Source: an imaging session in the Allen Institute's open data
# After the picture has gone: inhibitory neurons give a second volley in the visual cortex of an idle mouse

The inhibitory neurons in this patch of visual cortex answer each picture twice. The first volley builds while the picture is on the screen and is strongest in the deeper cells. The second peaks at every depth a third of a second after the picture has vanished, when there is nothing to see. One cell in ten, all in the upper 200 µm, saves its main response for that empty moment. These cells are active together across the whole imaged field, depend on visual stimulation for much of their activity, and quieten when the animal runs.

The mouse was supposed to lick whenever the picture changed. It did so on 1 of 347 chances. Instead it spent the hour alternating between long runs and long rests, so the session shows what pictures and bodily state do to an inhibitory network with almost no licking or reward mixed in.

## The circuit and the experiment

Cortical inhibition comes from several families of cells. Parvalbumin (PV) cells inhibit the cell bodies of excitatory neurons, and somatostatin (SST) cells inhibit their dendrites. VIP cells mainly inhibit other interneurons. Neurogliaform cells, common in and near layer 1, spread a slower and more diffuse inhibition. Here all families carried the same calcium indicator, jGCaMP8s. They can be watched side by side, but none can be identified with certainty.

The animal was a four-month-old female. Eight planes of primary visual cortex, each 400 µm wide and between 40 and 296 µm deep, were imaged 10.7 times a second. They held 453 usable cell bodies, counting only once those seen in two planes. Activity is given as a percentage of each cell's fluorescence at rest during the task, corrected for slow drift and for light from the surrounding mesh of fibres, the neuropil.

A natural image appeared for 0.25 s every 0.75 s, with grey in between. It repeated several times and then changed to another of eight images. On 209 occasions a flash was omitted. Five minutes of grey screen came before and after this hour, and a short film ended the session. In the protocol this is a later session with a second image set, so the pictures were presumably neither brand new nor long familiar. The mouse stood still for 57% of the hour and ran for 30%, typically at 26 cm/s.

## Each picture sets off two volleys

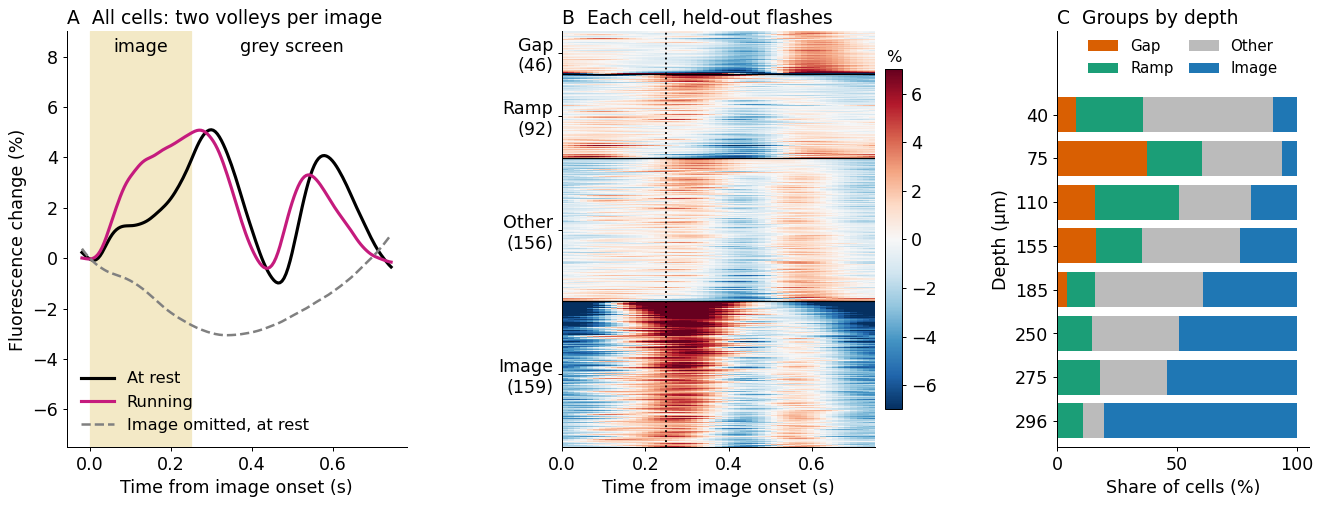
In the resting mouse, the population's response to a repeated image peaks 0.30 s after image onset, falls to a trough at 0.47 s and peaks again at 0.58 s (panel A). The tip of the second peak stands nearly 5% above the troughs on either side. Averaged over about a tenth of a second, as sizes are from here on, the difference is 2.5%. It is significant in 87% of cells and follows all eight images. The population shows an upward bump at that moment after 84% of single flashes, against 40% of omitted ones.

The second volley is a consequence of the last picture and does not anticipate the next. When a flash is omitted, the volley that would have followed is missing too. It needs no locomotion, since it is clearest when the wheel is still. The neuropil shows it as well, but 66% of cells keep it even when the whole neuropil signal is subtracted.

Running makes the volley earlier and smaller. It then peaks about 35 ms sooner and measures 1.5%. The shift in timing holds when runs and rests from the same part of the session are compared.

The two peaks are 0.28 s apart, equivalent to about 3.6 Hz. Other work has shown that familiar stimuli evoke oscillations near 5 Hz in mouse visual cortex (Gao, Lim and Chubykin, 2021, Journal of Neuroscience). The second volley may be one cycle of such a rhythm, with the network rebounding after the inhibition that the picture recruited. If so, the rhythm is heavily damped: an omission leaves room for a third peak, and at most a faint shoulder appears. A slow response to the picture's disappearance is equally possible, because every picture lasted the same time.

## Some superficial cells specialise in the gap

Cells share out the two volleys unequally (panels B and C above). Three kinds of response stand out. They were assigned on half of the flashes, and their basic response sizes come from the other half. "Image cells" (159) rise by more than 3% during the picture. "Ramp cells" (92) climb when a picture is omitted. "Gap cells" (46) decline during a repeated picture, jump by more than 3% afterwards, and do not climb in omissions. The other 156 cells are weak or mixed.

Depth sorts these responses. Image cells make up 8% of the cells at 40–75 µm, roughly layer 1, but 61% at 250–296 µm, or 35% if the whole neuropil signal is subtracted. Gap cells make up 22% of the shallow cells, mostly at 75 µm, and 13% at 110–185 µm. None of the 167 deeper cells qualified, and only a few do with the whole neuropil subtracted. Stricter or looser thresholds give between 20 and 55 gap cells. The second volley itself does not favour the surface: it measures 3.1% in the deep cells and 2.4% in the shallow ones. What the shallow cells lack is a strong first volley.

The gap cells' burst measures about 6% from trough to peak, or 9% at its tip, and it belongs to the cells themselves. It is about twice the rise in the neuropil around them, and nearly nine tenths of it survives subtracting that signal entirely. All 46 cells rise after every one of the eight images, and the size of their joint rise identifies the image on only 19% of flashes, where chance is 12.5%. But the burst rides on a sustained level that does depend on the picture. The median gap cell sits about 15% higher through repeats of its best picture than of its worst, and the group's level at the peak of the burst identifies the image on 54% of flashes. The burst is no larger after a change than after a repeat, although a changed picture does raise these cells modestly while it is on the screen.

The burst weakens a little over the hour. At rest it shrank from 6.2% in the first third to 5.2% in the last, both in cells that drifted into focus and in cells that drifted out. The second volley faded in the other cells too, while the image cells' first response held up. Habituation and a slow change of arousal are both plausible causes.

What gap cells are is a guess. Their depth suggests neurogliaform cells or their neighbours. Bugeon and colleagues (2022, Nature) found that one neurogliaform subtype and a putative layer 1 VIP type favour rest over running, as gap cells do, though so do PV basket cells. A preprint by Huang and colleagues (2024) reports instead that neurogliaform activity increases with locomotion. If gap cells do supply slow inhibition to the upper layers, it would arrive just before the next picture.

## Ramp cells treat an omission as the start of a grey screen

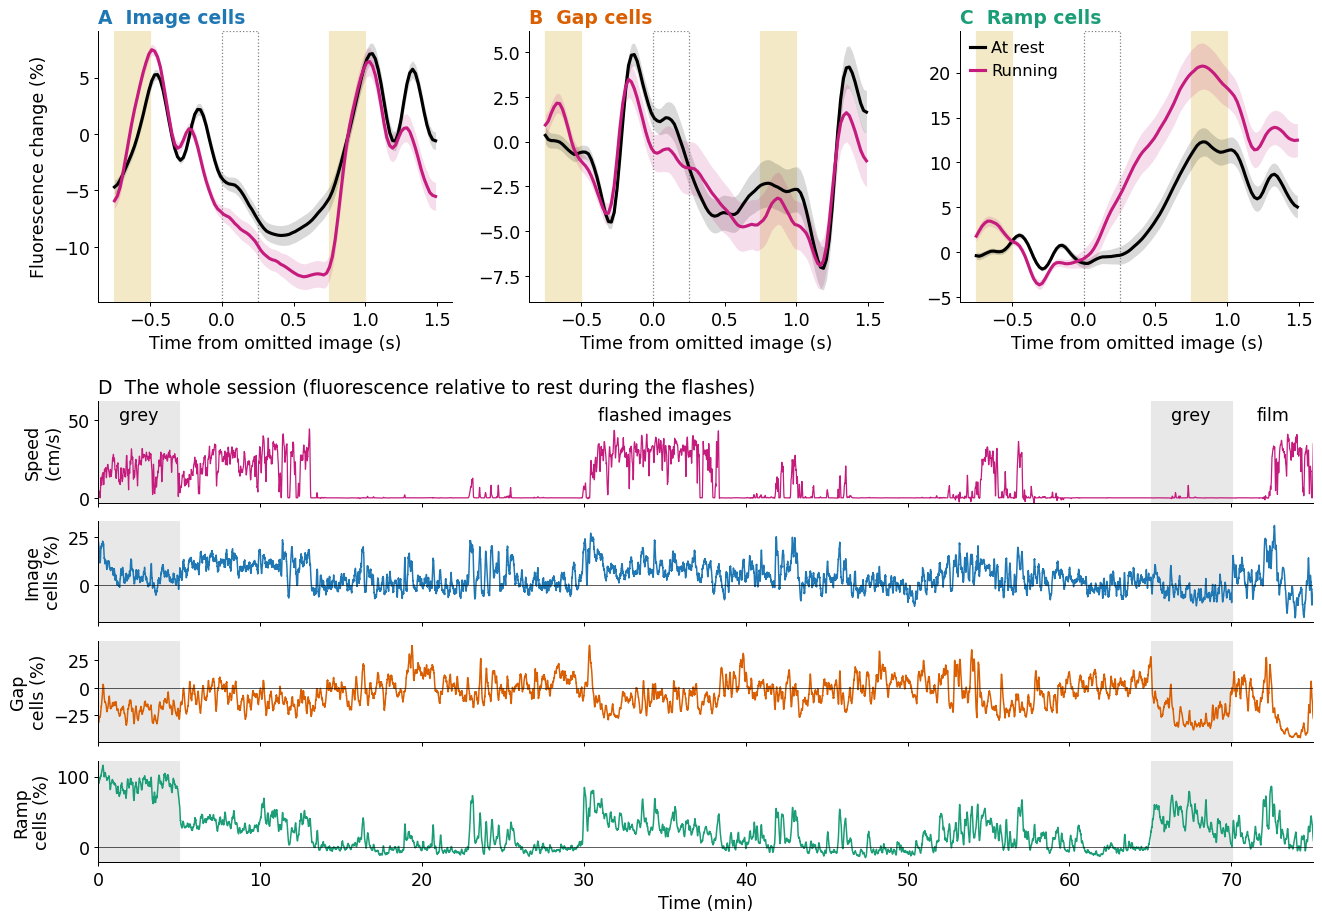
When a picture fails to appear (dotted outline in panels A–C), image cells and gap cells run down, while ramp cells climb until the next picture arrives. Such ramps are known from VIP cells viewing familiar images (Garrett and colleagues, 2020, eLife), so many ramp cells are probably VIP cells. Here they ramp in an animal that is earning almost nothing.

A ramp could signal a broken expectation, but two observations favour something simpler. First, the same cells are highly active on a grey screen that goes on for minutes (panel D). When the flashes began, the median ramp cell dropped by 41% of its resting level, with running compared against running. When the flashes ended, it rose by 36%, with rest compared against rest. Of the 92 cells, 82 preferred grey at both transitions. Across all 453 cells, the response to an omission predicts the response to the long grey period with a rank correlation of 0.76.

Second, the ramp does not keep the stimulus's time. In the running mouse it is already starting when the picture is due, as it also does before pictures that do appear, and it reaches 18% late in the omission. At rest it takes until about 0.3 s and reaches 8%. Such a slip with the state of the body is hard to square with a signal tied to the expected moment, although the tail of the second volley may hide the start of the weaker resting ramp.

The likely mechanism is release from suppression. The stream of pictures holds these cells down, perhaps through SST cells, and they recover when it pauses, faster if running is also driving them. Nitzan and Buzsáki (2025, Science Advances) similarly found that spiking in visual cortex ramps through omissions without a response locked to the missing image. A predictive contribution is not excluded.

Gap cells do the reverse, although they too are active when the screen is blank. After the last flash 41 of the 46 lost activity, and the median cell fell by 26%. Ramp cells favour the absence of pictures, whereas gap cells need a picture to have just been there.

## Running changes which interneurons are active

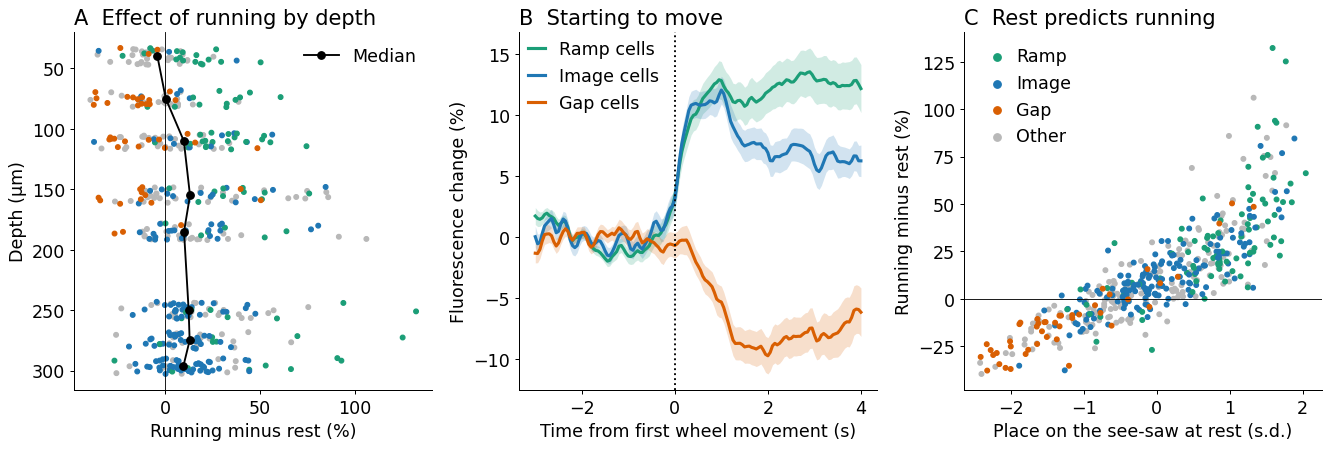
Running raised 46% of cells by more than a tenth and lowered 18% by more than a tenth. The suppressed cells lie mostly near the surface: they make up 35% of the shallowest cells and 7% of the deepest (panel A). The median ramp cell gained 28% and the median image cell 7%. The median gap cell lost 13%, and 40 of the 46 went down, though their burst after each picture persisted.

Each cell kept its preference between the earlier and later parts of the hour, with a correlation of 0.92. The gap cells' suppression did deepen, from 5% to 15%. Movement of the brain is an unlikely cause. A vertical shift would brighten a cell in one plane and dim it in the next, yet 77 cell outlines stacked in neighbouring planes showed matching running effects, with a correlation of 0.74.

The groups switch in sequence (panel B). Across 66 starts from stillness, most of which did not become sustained runs, ramp cells and image cells rose together as the wheel first stirred, by 8% and 9% in the first half second. They gave little advance warning: between 0.5 and 0.1 s beforehand they were up only about 1%, within the noise. Gap cells barely moved in the first half second, and were 8% down between one and three seconds after the start. Calcium signals fall more slowly than they rise, which may exaggerate this lag.

This order would fit an arousal signal that first excites ramp and image cells, some of which then inhibit gap cells. Acetylcholine could also push the groups directly, since interneurons that favour rest tend to express its inhibitory receptors (Bugeon and colleagues, 2022). The recording cannot separate these routes.

## The same see-saw tips while the mouse stands still

With the average effects of the pictures and slow trends removed, interneurons in the resting mouse still fluctuate together from flash to flash. The mean correlation between two cells is 0.16. Response type matters far more than distance. Two gap cells correlate at 0.37 and two ramp cells at 0.32, but a gap cell and a ramp cell at less than 0.1. Cells within 50 µm of each other horizontally average 0.18, and cells more than 300 µm apart 0.16. Gap cells that far apart still correlate at about 0.3.

Two patterns dominate. In the first, 98% of cells rise and fall together, which accounts for 19% of the variance. The second, with 11%, is a see-saw that has gap cells at one end and ramp cells toward the other. With the cells shuffled in time, no pattern reaches 1%. The common rise and the see-saw roughly cancel for pairs of gap and ramp cells, which is why those pairs look independent.

A cell's place on the resting see-saw predicts how it responds to running, with a rank correlation of 0.89 (panel C above). The figure is still 0.83 using only moments at least ten seconds from any appreciable wheel movement. Running therefore seems to push the network along an axis on which it already moves. Fluctuating arousal is the probable driver, though no pupil or face measurements were available to confirm it.

Cells fill this axis continuously, and attempts to divide them into sharp clusters were only moderately repeatable. The named groups are best read as regions of a continuum. That agrees with the smooth ordering of interneuron subtypes by brain state that Bugeon and colleagues described.

## Changes reach the cortex and the legs, but not the tongue

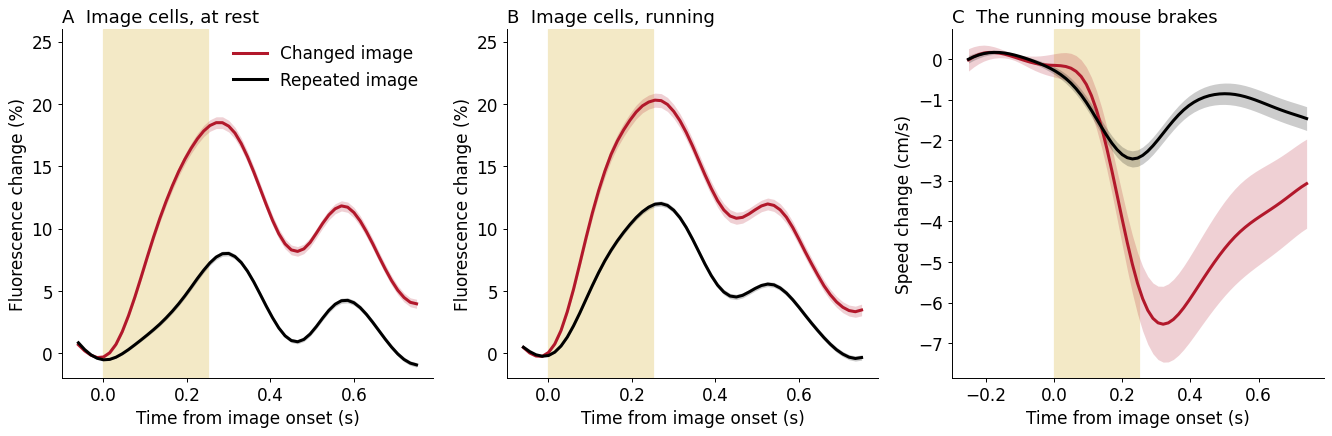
Although the mouse did not report changes, its interneurons registered them. A changed image raised the average cell by 9.1%, against 2.5% for the repeat just before. The response was significantly larger in 83% of cells and smaller in none. On held-out trials the population told a change from a repeat 86% of the time, against about 50% with shuffled labels, and did equally well at rest and in running.

This activity is dense. Each image, when newly changed, drove between 38% and 76% of cells, and the median cell answered five of the eight. Most cells vary around a sustained level. Only about 6% had the strongly skewed activity that marks rare, large events, and ramp cells were the most episodic group. Even so, the pattern of activity across the population, which builds up over repeats, identified which repeated image was showing on 99% of single flashes. The rise on each flash alone did so on 59%.

Repetition and rest together remove most of the fast part of the response (panels A and B). About 0.12 s after onset, image cells in the resting mouse have risen 8.9% for a change but only 1.8% for a well-repeated image. In the running mouse the figures are 12.3% and 6.1%. Running adds roughly four points to both, so a change stands out proportionally more at rest. Most of the loss occurs by the first repeat, as expected if inputs specific to that picture adapt and a new picture arrives through fresh ones.

The animal's behaviour shows that it saw at least some of the changes. While running, it slowed by 1.9 cm/s after a repeat and by 5.7 cm/s after a change (panel C). The extra braking faded, from about 6 cm/s in the first run to almost nothing across the 21 changes it ran through late in the session; its slower pace by then explains only part of this. The interneurons' extra response to change did not fade: it was 5.7% in the first quarter of the hour and 7.3% in the last. A strong change signal in these cells is evidently not enough to produce action. The mouse licked after only one of five free drops of water at the start, so the missing licks probably reflect low motivation, though a badly placed spout cannot be excluded.

## How far this goes

These are observations from one column of cortex in one disengaged mouse. The comparison between running and rest leans on two long runs, each transition between flashes and long grey happened once, and the focus drifted by up to about 10 µm. Calcium reports spiking slowly and indirectly, and excitatory cells were not recorded, so the effect of either volley on its targets is inferred. Whether an attentive animal shows the same second volley is open. Two experiments would settle most of the rest: varying how long each picture lasts, to distinguish a rebound from a response to its disappearance, and identifying the gap cells by the genes they express.

